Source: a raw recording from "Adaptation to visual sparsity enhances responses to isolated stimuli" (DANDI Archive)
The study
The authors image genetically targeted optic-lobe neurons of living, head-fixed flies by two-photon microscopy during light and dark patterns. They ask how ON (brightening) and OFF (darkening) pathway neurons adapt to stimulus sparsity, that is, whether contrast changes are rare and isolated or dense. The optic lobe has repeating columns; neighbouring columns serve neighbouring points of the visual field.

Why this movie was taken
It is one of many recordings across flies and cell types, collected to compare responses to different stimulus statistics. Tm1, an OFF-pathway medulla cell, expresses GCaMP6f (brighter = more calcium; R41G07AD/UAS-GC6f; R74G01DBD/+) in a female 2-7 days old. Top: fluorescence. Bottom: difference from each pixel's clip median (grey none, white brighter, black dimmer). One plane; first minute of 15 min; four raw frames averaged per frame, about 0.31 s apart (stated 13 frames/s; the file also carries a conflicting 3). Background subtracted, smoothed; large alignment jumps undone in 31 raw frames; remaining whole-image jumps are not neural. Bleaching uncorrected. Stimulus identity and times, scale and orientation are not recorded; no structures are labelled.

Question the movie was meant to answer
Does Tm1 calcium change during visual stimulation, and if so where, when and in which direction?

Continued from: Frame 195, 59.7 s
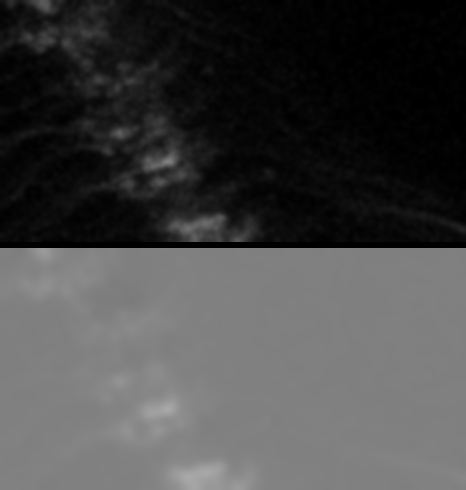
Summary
Tm1 cells relay darkening from the lamina to the motion detector T5, roughly one cell per column, so neighbouring arbors map neighbouring points in space. Darkening probably depolarizes Tm1 through L2 and other OFF inputs, and GCaMP6f reports the resulting calcium. The band began near rest, stayed weakly raised from 0.6 to 3.7 s, and then gave seven population-wide responses about 2.1 s apart, peaking from about 5 to 17.5 s in largely the same clusters. After rest, calcium swept along the band at about 27, 38, 46.5 and 56 s, each sweep taking about 0.7 to 1.0 s from column to column, with quiet or weak, patchy periods between.

The sweeps form two opposed pairs. The second reverses the first and the fourth reverses the third. The third and fourth cross the band faster, with a front turned by about 65 degrees in the tissue, so four different directions of stimulus motion are likely. From 57.8 s the cells responded in a patchwork resembling the early pulses.

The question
Largely yes. Tm1 calcium clearly changes, nearly always upward from rest: in rhythmic responses across much of the band (5.2 to 17.5 s), in ordered sweeps (26.8–28.0, 38.2–39.7, 46.5–47.7, 55.7–56.9 s) and in a few separate columns (weakly at 43–46 s, more clearly at 49–51 s). Arbors change most, and neurites beside the band often join. Whole-image motion or bleaching would not produce such local, ordered changes, and the resting level did not decline progressively across the quiet periods. Rest sits slightly below the median because activity raises the median, so it is not evidence of inhibition; from other work, Tm1 responds to dark bars but not to bright ones (PMC8371135). A Tm2 recording from another fly (rec_16123921) shows a rise from 0.3 to 4 s and four sweeps within about a second of these, in the same order of directions along its band. That strongly suggests one shared stimulus sequence, although its Tm2 cells do not clearly show the 2.1 s rhythm. Without stimulus records, the link to darkening, the response delay and any adaptation to sparsity remain unproven.

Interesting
First, Tm1 cells recruit strongly in all four sweeps. This fits columns each reporting local change, with direction computed later in T5. I am confident of the different orders, less so of equal strength. Aligning stimulus records and measuring each column's peak for matched edges would test it.

Second, the curved neurite and the middle cluster it approaches change their relative timing with sweep direction: the neurite leads in the first sweep and trails in the second and fourth. It probably belongs to columns elsewhere in visual space, rather than clearing calcium more slowly. Confidence is moderate. Sparse labelling of single Tm1 cells, with faster imaging of axon and arbor together, would settle it.

Third, a middle cluster forms a bright rim around a dimmer centre (27.7, 38.8, 50.5 s), but not during the patchwork at 58.5 s. In the lobula, terminals of Tm1, Tm2, Tm9 and CT1 pack into columnar units (PMC6338461), so unlabelled partners could fill the centre if this layer is the lobula; different active cells or uneven indicator could also explain it. Confidence is low. Co-labelling Tm1 and other columnar neurons, with high-resolution stacks, would show what fills the centre.

